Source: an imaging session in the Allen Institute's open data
# Cells that trade places without changing: stripe position and a 4 Hz rhythm in a novice mouse's visual cortex

A little over half an hour into this session, some 900 neurons in primary visual cortex (V1) reversed their preference between two striped patterns. Cells that had answered the first now answered the second, and the others did the opposite. It looks like wholesale rewiring in an animal that is learning a task. Almost certainly it was not. The cells kept their relations to one another, and the whole pattern of activity slid, as it would if the eye had drifted sideways by the width of one stripe.

That slide is visible because many cells here, especially the deeper ones, go on reporting a motionless image for as long as it is shown. Their report has a second peculiarity. When the mouse sits still, the column repeatedly drops into a rhythm of about four beats a second, which removes much of its activity and leaves the message readable.

## The circuit and the experiment

Signals from the eye pass through the thalamus and enter V1 mainly in layer 4, from which they spread to layers 2/3 above and layer 5 below. Many V1 neurons are "simple cells", with adjoining zones that prefer light and dark. Such a cell needs stripes at the right orientation and also in the right position, called spatial phase. Most excitatory cells in mouse V1 are of roughly this kind (Niell and Stryker, 2008).

The mouse, a three-month-old male, made the calcium indicator jGCaMP8s in excitatory and inhibitory neurons alike, tethered to ribosomes to concentrate it in cell bodies. A two-photon microscope followed 2,916 cells in a column 400 µm wide, at eight depths from 39 to 317 µm, about 9.5 times a second. Activity is given as ΔF/F, the percentage rise in fluorescence over baseline.

The animal was head-fixed on a wheel, at the first stage of a change-detection task (Groblewski and colleagues, 2020). A stationary grating filled the screen and switched between vertical and horizontal 336 times in an hour, typically after 9 seconds, with no blank between. A lick within a second of a change earned water, and 27 unscored changes brought it free. Each orientation came in two versions, A and B, here called twins, which by the protocol have their black and white bars exchanged. The labels vertical and horizontal follow the usual convention for the logged angles. The mouse had barely learned the task, and caught 30 of 309 scored changes.

All measurements below come from this one session. Published work is cited as such.

## 1. Preferences reverse for vertical stripes only

A change of grating excited 60% of the cells, and many cared greatly where the bars fell. Among 568 cells that preferred horizontal to vertical stripes, activity on separate trials averaged 22% ΔF/F a few seconds into the better horizontal twin, 4.9% for the other and 2.0% for vertical stripes. For 55% of them the wrong position removed at least three quarters of the advantage of the right orientation, as expected of simple cells. About a quarter answered both twins well.

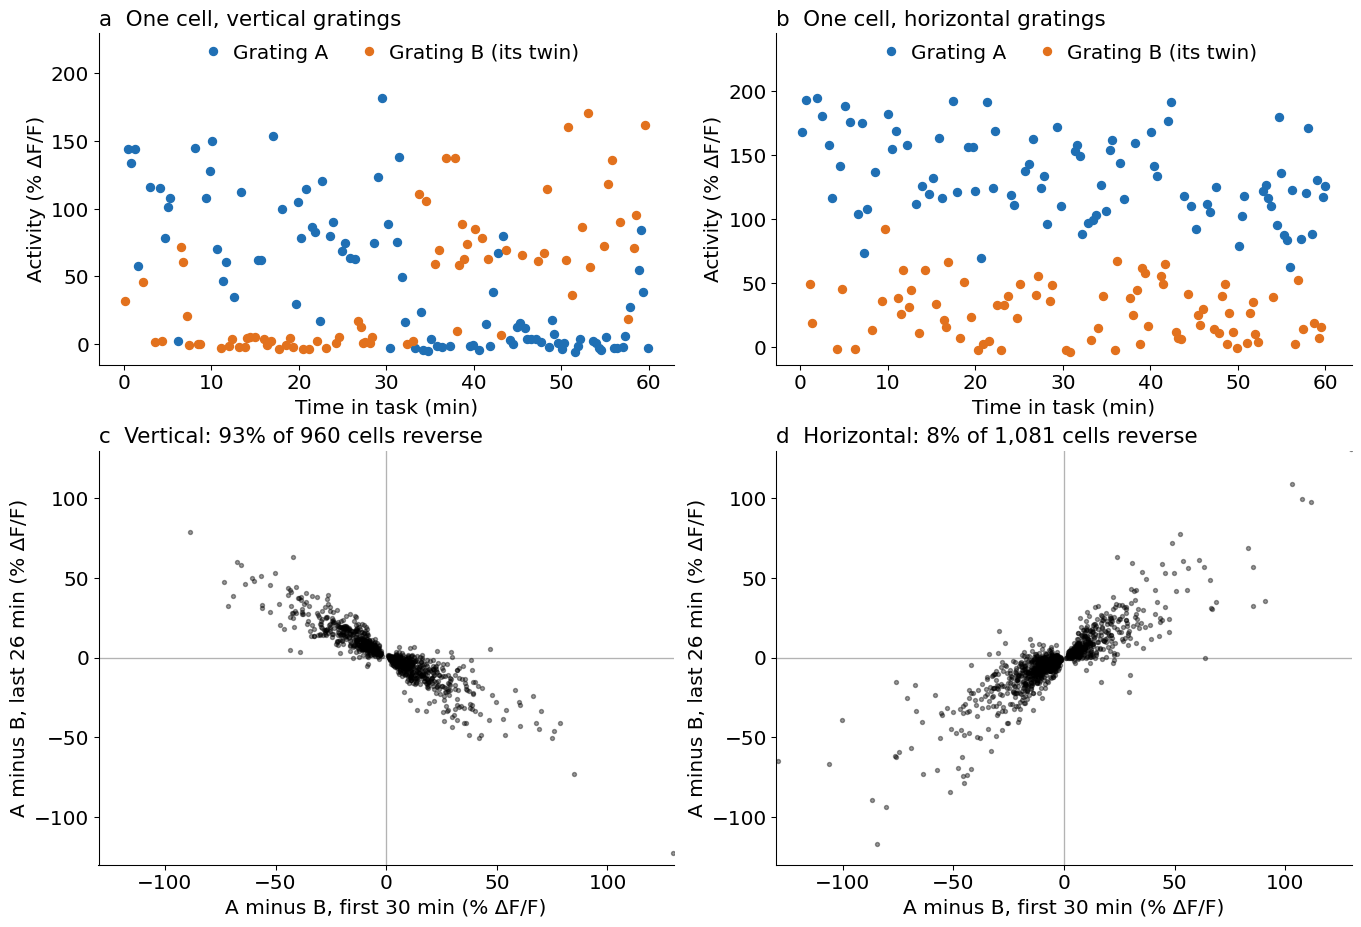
In the first 30 minutes, 960 cells reliably distinguished the vertical twins. In the last 26 minutes, a period chosen to follow the reversal, 93% of them preferred the other twin (panels a and c). Of 1,081 cells that distinguished the horizontal twins, only 8% reversed (b and d).

A reader of this population, trained on the early period, would later have named the vertical twin correctly on just 11% of trials, far below chance. The information was still there, since a reader trained within the late period scored 91%. The early reader remained perfect for the horizontal twins, and perfect for vertical against horizontal.

The reversal involved 86 to 96% of the selective cells in every plane from 80 µm down, though only two of nine in the sparse top plane. It held at 90% among trials without running. The focal plane ended within 1.5 µm of where it began. A fading indicator, shifting tissue or falling arousal would in any case be hard put to invert one pair of responses and spare the other.

## 2. The cells keep their places on a circle

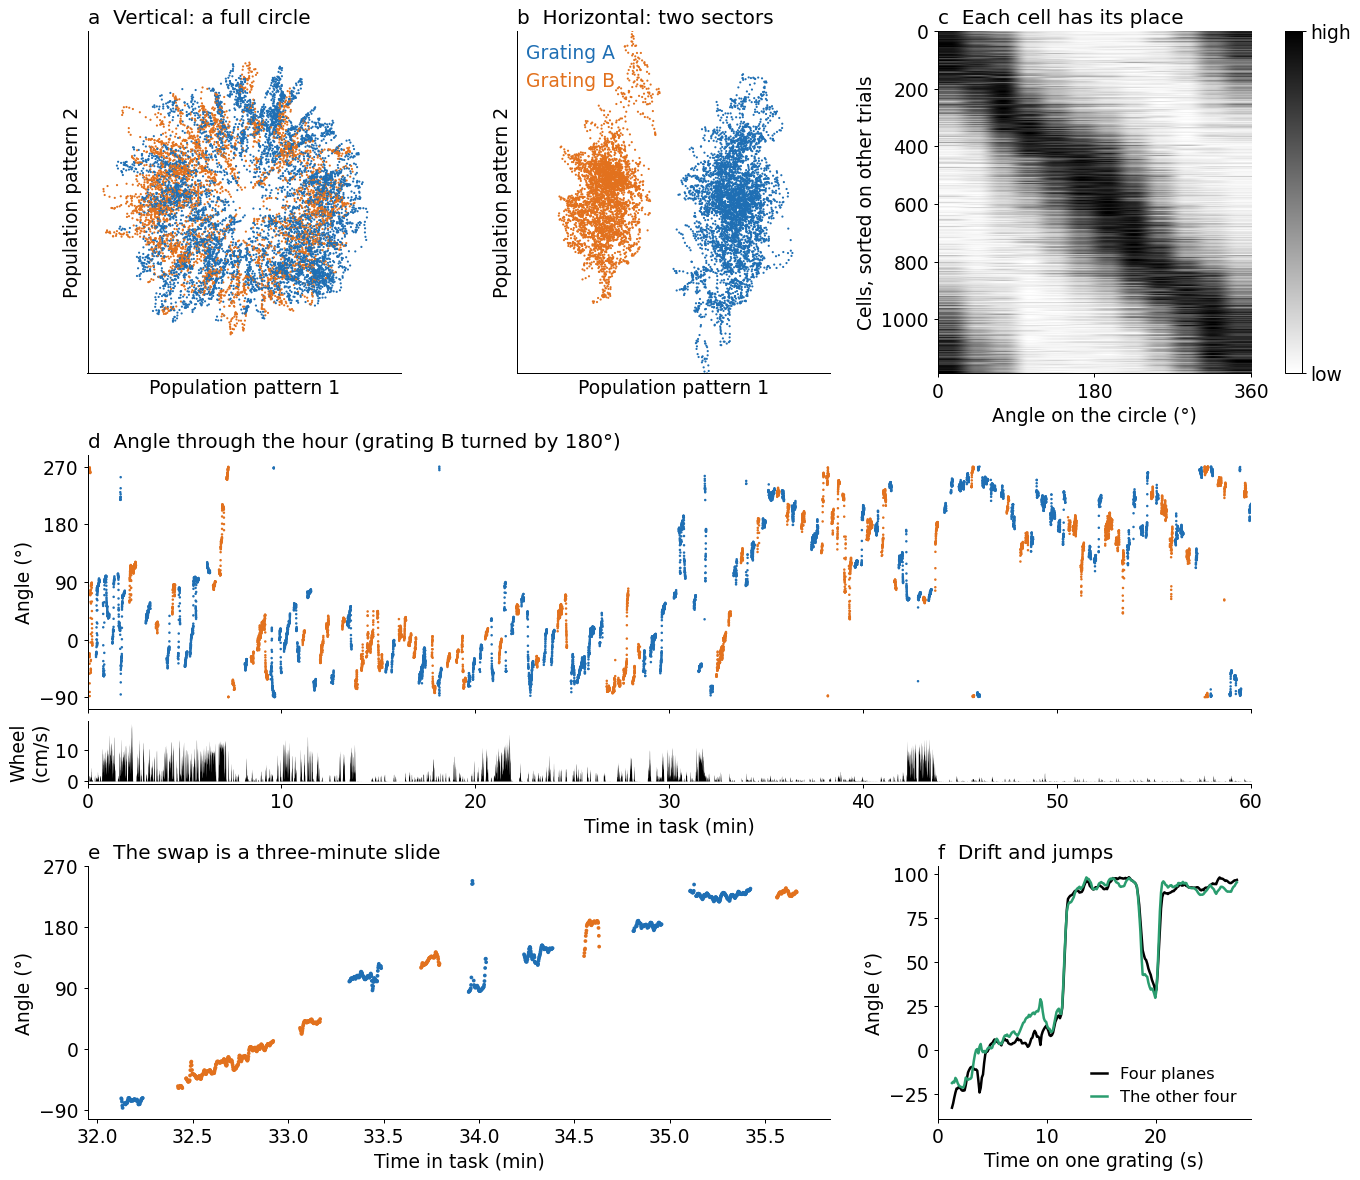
The explanation begins with what the population does while a grating simply stays on. Panels a and b plot each moment outside the rhythm by the strength of the two dominant patterns of activity, setting aside the rise and fall common to all cells. Horizontal gratings give two separate clouds, one for each twin. Vertical gratings give a complete circle. Two fixed images produce a continuous, closed family of cortical states.

Each participating cell occupies one arc of this circle (c). For 1,188 cells, 41% of the total, the angle predicted more than a tenth of the variation in activity during vertical gratings, even though the angle was taken from cells in other planes and tested on separate trials. No cell reached that level when the timing was shifted. Nor, over the whole hour, did the identity of the twin predict that much for any cell. The typical arc was 116° wide at half height. Mean activity ran from 41% ΔF/F at a cell's preferred angle to 1% at the opposite one.

These places were stable. Between the early and late periods a cell's preferred angle moved by a median of 9°, and 98% moved by less than 45°. The same cells that reversed their answer to the screen held their position relative to their neighbours.

The circle behaves like spatial phase. Sliding a grating by one full cycle restores the original image, so phase is circular, and exchanging black and white amounts to half a turn. When one vertical grating was followed, after a horizontal interlude, by the same grating, the population returned to a median of 24° from its previous angle, on either side. When it was followed by the twin, the population reappeared 172° away on average, with similar scatter. Angles here are therefore best read as fractions of a stripe cycle, not degrees of visual field. Cells with different preferred angles were intermingled, with at most a faint spatial order.

## 3. The angle moves the way an eye moves

Two interleaved sets of four planes agreed on the angle to a median of 5° from moment to moment, against about 100° when their timing was mismatched (f). Something common to the whole column was moving it, in two ways.

One was slow drift. In the first 35 minutes, the angle crept in the same direction during 82% of presentations that had no jump, at a median of 1.7° per second. Afterwards this drift fell below 0.4° per second. The other was an abrupt step. There were 51 clear jumps, with a median size of 74°, while the screen stayed unchanged. Of these, 48 fell within about a second of a wheel movement or a lick. Jumps came 4.2 times a minute around movement and 0.4 times a minute in stillness.

The great reversal was one long slide (d and e). At minute 32 the mouse ended a bout of running, having already nearly given up licking. Over the next three minutes the angle advanced by about 300°, passing through the intermediate values. It then wandered around a position roughly half a turn from where it had spent most of the first half hour. So gradual a passage argues against a mislabelled stimulus.

Head-fixed mice are known to move their eyes mainly horizontally, and their saccades accompany attempts to turn the head (Meyer and colleagues, 2020). A sideways eye movement carries vertical stripes across the retina but slides horizontal stripes along their own length. That one fact would explain the circle, the jumps, the drift and the sparing of horizontal gratings. It remains an inference, because no eye measurements were available. That disengagement let the eye settle in a new resting position is a further guess.

Behaviour is known to contribute to apparent drift in cortical codes (Sadeh and Clopath, 2022). This session shows how large such an effect could be: a nearly complete inversion of tuning that needs no synapse to change.

## 4. Shallow cells mark the change, and deeper cells more often hold the image

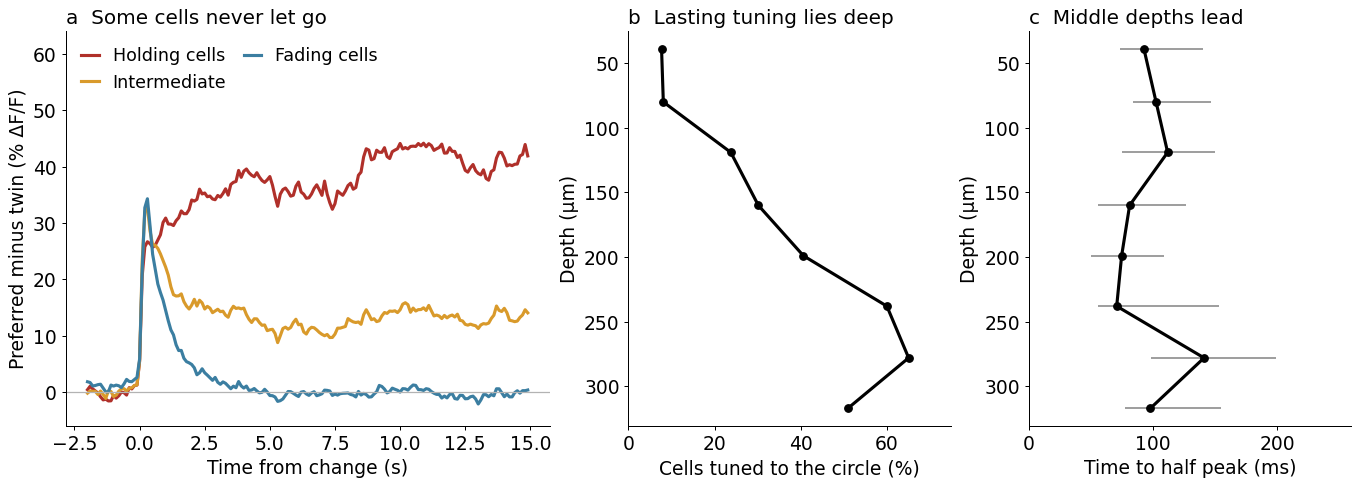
Cells differed greatly in how long they reported a grating. Of 594 cells whose first response distinguished the horizontal twins, 38% lost at least three quarters of that preference within a few seconds. Another 26% kept at least three quarters of it, and the rest lay between. These are divisions of a continuum, but they predicted the cells' responses on 21 separate, unusually long presentations (a). After 11 to 15 seconds the fading cells carried nothing. The holding cells' preference had grown from 26% to 41% ΔF/F, although slow accumulation of calcium could contribute to the growth.

Fading cells made up 62% of these cells down to 119 µm, but only 26% from 238 µm down. Holding cells rose from 13% to 34% over the same range. Tuning to the circle, which requires lasting activity, likewise climbed from 8% of cells in the top two planes to 65% at 278 µm (b).

The order of arrival was different (c; lines span the middle half of cells). Among 1,018 strongly responding cells, those at 160 to 238 µm reached half their peak first, at a median of 77 ms. Cells at 317 µm followed at 98 ms, and those at 80 to 119 µm at 107 ms. The slowest, at 141 ms, lay at 278 µm, directly beneath the fastest plane. These times include the indicator's delay, but a cell's timing repeated well between independent sets of trials (rank correlation 0.86).

A plausible guess is that cells near the thalamic input inherit a continuing signal, and that adaptation and inhibition remove its steady part on the way upward. That is probably incomplete, since the plane richest in lasting tuning was also the slowest. The early planes may include layer 4, and the larger cell bodies at 317 µm (15 µm across, against 13) may belong to upper layer 5. That would put the layers shallower than usual, and no histology confirms it.

## 5. Stillness brings a 4 Hz rhythm that quiets the deep cells

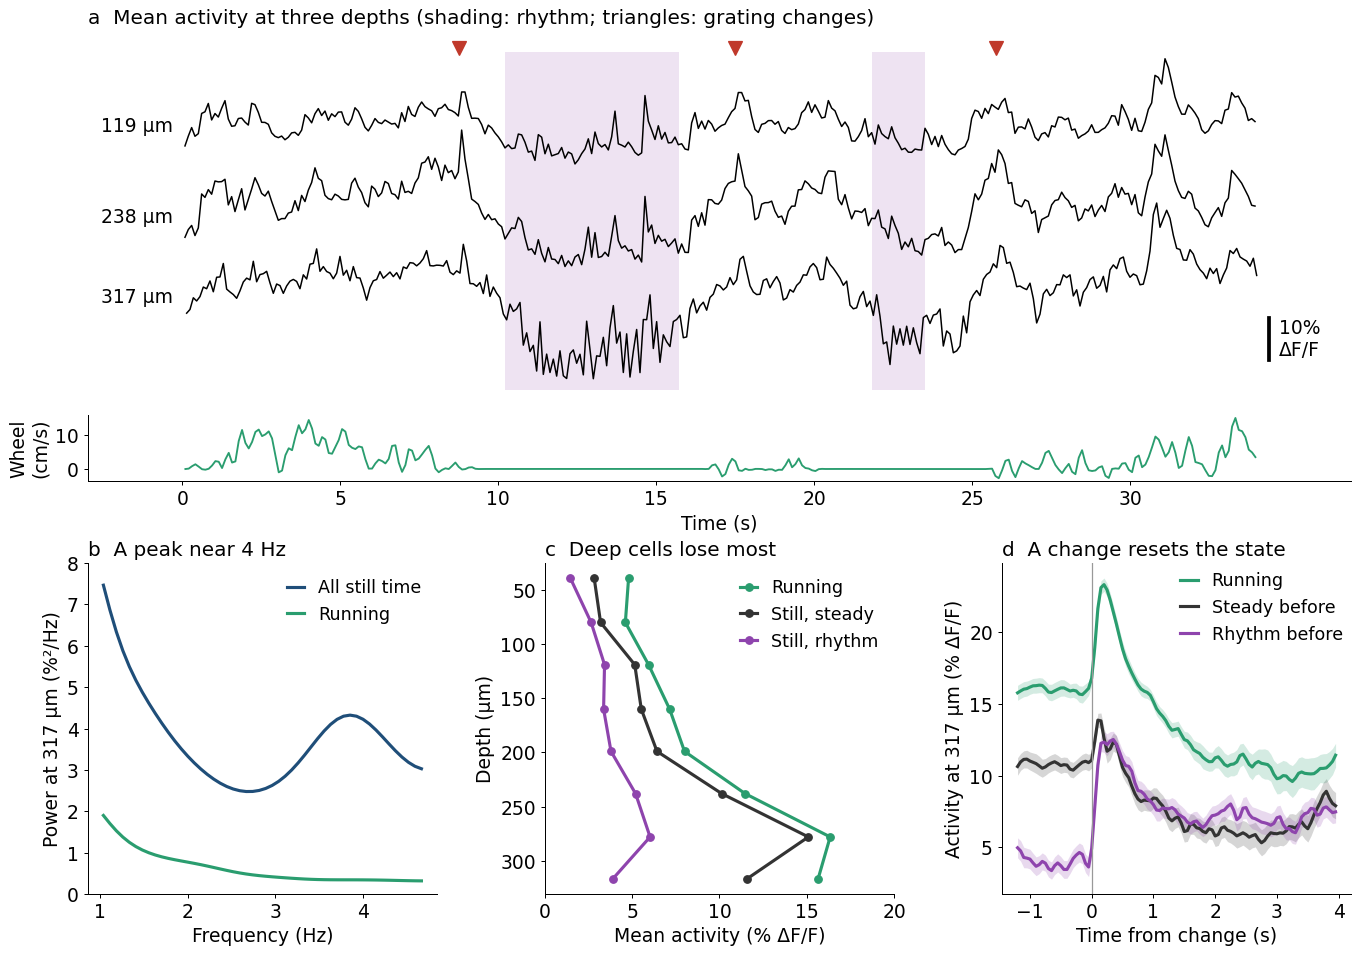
The column alternated between steady activity and bouts in which mean activity fell and began to pulse, with a spectral peak at 3.7 Hz (a and b). There were 394 bouts, with a median length of 2.7 seconds, filling 39% of the recording. A stricter or looser criterion gives 30 to 48%. The rhythm occupied 63% of still time and 2% of running time. It was not just a product of late fatigue, since it already filled 56% of still time in the first quarter of an hour.

All depths pulsed together, within about 10 ms of the deepest plane, where the pulses were largest. The deep cells also lost the most (c). With the mouse still in both cases, mean activity at 278 µm fell from 15% ΔF/F in the steady state to 6% in the rhythm. The upper planes lost a third to a half of their much lower activity, except at 80 µm, where it fell only from 3.2% to 2.7%. At 278 µm, two moments of stillness could thus differ far more than steady stillness differed from running (16%).

Overall, 62% of cells were reliably less active during the rhythm. About 6% were more active, for the same grating and time since a change, and only 2% reliably so within single presentations. Nearly all of these lay at 238 µm or above. They were also quick and vigorous responders to a change, reaching half peak at 67 ms, against about 125 ms for the suppressed cells. A guess is that they favour input that follows a pause, which both a new image and each beat would supply. Against the simplest version of that idea, the fading cells as a group were not reawakened by the rhythm.

Brain motion is an unlikely source. The pulses were weakest when the animal ran, and they depended on what a cell was seeing: 83% of cells selective for a horizontal grating pulsed more strongly during that grating than during its twin.

Electrical recordings have described a 3 to 5 Hz rhythm in awake mouse V1, likened to the human alpha rhythm and tied to the loop between thalamus and cortex (Einstein and colleagues, 2017; Nestvogel and McCormick, 2022). This is probably the same event. If the thalamus switches from steady firing to bursts separated by silence, cells that depend on its continuous drive should lose most. The thalamus was not recorded here.

## 6. The rhythm dims the image, and a new image cuts through

During the rhythm, selective cells' preference between the horizontal twins shrank to 62% of its steady value. The proportion was broadly similar across depths, so the greater deep loss partly reflects having more to lose. The pattern itself survived. A single tenth of a second of population activity identified the screen as vertical, horizontal A or horizontal B about 99.9% of the time on separate trials. The cost appeared in small groups: 30 random cells scored 75% in the rhythm and 86% outside it.

Einstein and colleagues reported that this rhythm reduces visual responsiveness. Here a change of the whole screen briefly overrode it (d shows the deepest plane). In the still mouse, mean activity across all cells stood at 4.1% ΔF/F before 92 changes that arrived during the rhythm, and at 7.8% before 77 that arrived in the steady state. Afterwards it reached 9.7% and 9.6%. The pattern specific to the new grating was also equally strong. Running did make a difference, lifting activity after a change to 15%.

A change to horizontal stripes then provoked the rhythm afresh. When the mouse began in the steady state and stayed still, the rhythm filled 71% of the period two to three seconds later, against 45% with no change. For vertical stripes the difference, 46% against 32%, was not reliable. Horizontal gratings favoured the rhythm generally, at 69% of still time against 54%. A guess is that a strong volley recruits the inhibition that sets the loop ringing, and that vertical stripes, kept moving across the retina, tend to damp it.

## 7. Without a grating, the circle and the rhythm both recede

The session had only 20 seconds without a grating at each end, so these observations are tentative. The mouse was still for 92% of that time, yet the rhythm occupied only 4% of it. Fewer than 1% of similarly still 20-second stretches during the task were so free of rhythm. Sustained patterned input may help to drive it, though the start and end of a session may also be unusually arousing.

The cells did not fall silent. Mean activity was 4% ΔF/F before the task and 11% after it, against 8% in steady stillness with a grating. But the population left the circle and sat near its centre, at about 30% of the usual radius. Cells with similar preferred angles correlated at about 0.01, against 0.03 within single vertical gratings in stillness and 0.26 over the hour, as the angle roamed. The circle appears to be imposed by the image, with little sign that the cortex sustains it alone.

Only 5 to 12% of cells, depending on the criterion, neither rose after a change nor distinguished any grating. They formed 10 to 18% of the top two planes, against 2 to 8% from 238 µm down. They still followed the state of the column, with 59% falling during the rhythm. Many probably prefer features that four gratings do not contain.

## 8. V1 registers the changes that the mouse misses

In the first half hour the mouse caught 29 of 143 changes, or 20%, where its habitual licking alone would have caught about 12%. In the second it caught one of 166, although it still drank free rewards. Yet the first 0.3 seconds of the population's response signalled 275 of the 279 missed changes, with two false alarms at as many moments without a change. It also identified the twin on all 139 missed changes to horizontal.

Early activity was higher on hits than on misses in the first half hour, 15% against 11% ΔF/F. About half of that gap went with movement, prior activity and other differences between the trials, and the rest could reflect preparation to lick. The rhythm did not explain the failures, since it preceded 38% of hits and 36% of misses.

What this novice lacked was probably the link from a clear signal to an action, or the motivation to use it. The session also suggests what that link should draw on. Which cells answer a vertical grating can change from one minute to the next, while the distinction between vertical and horizontal, pooled over cells from all round the circle, held for the entire hour.

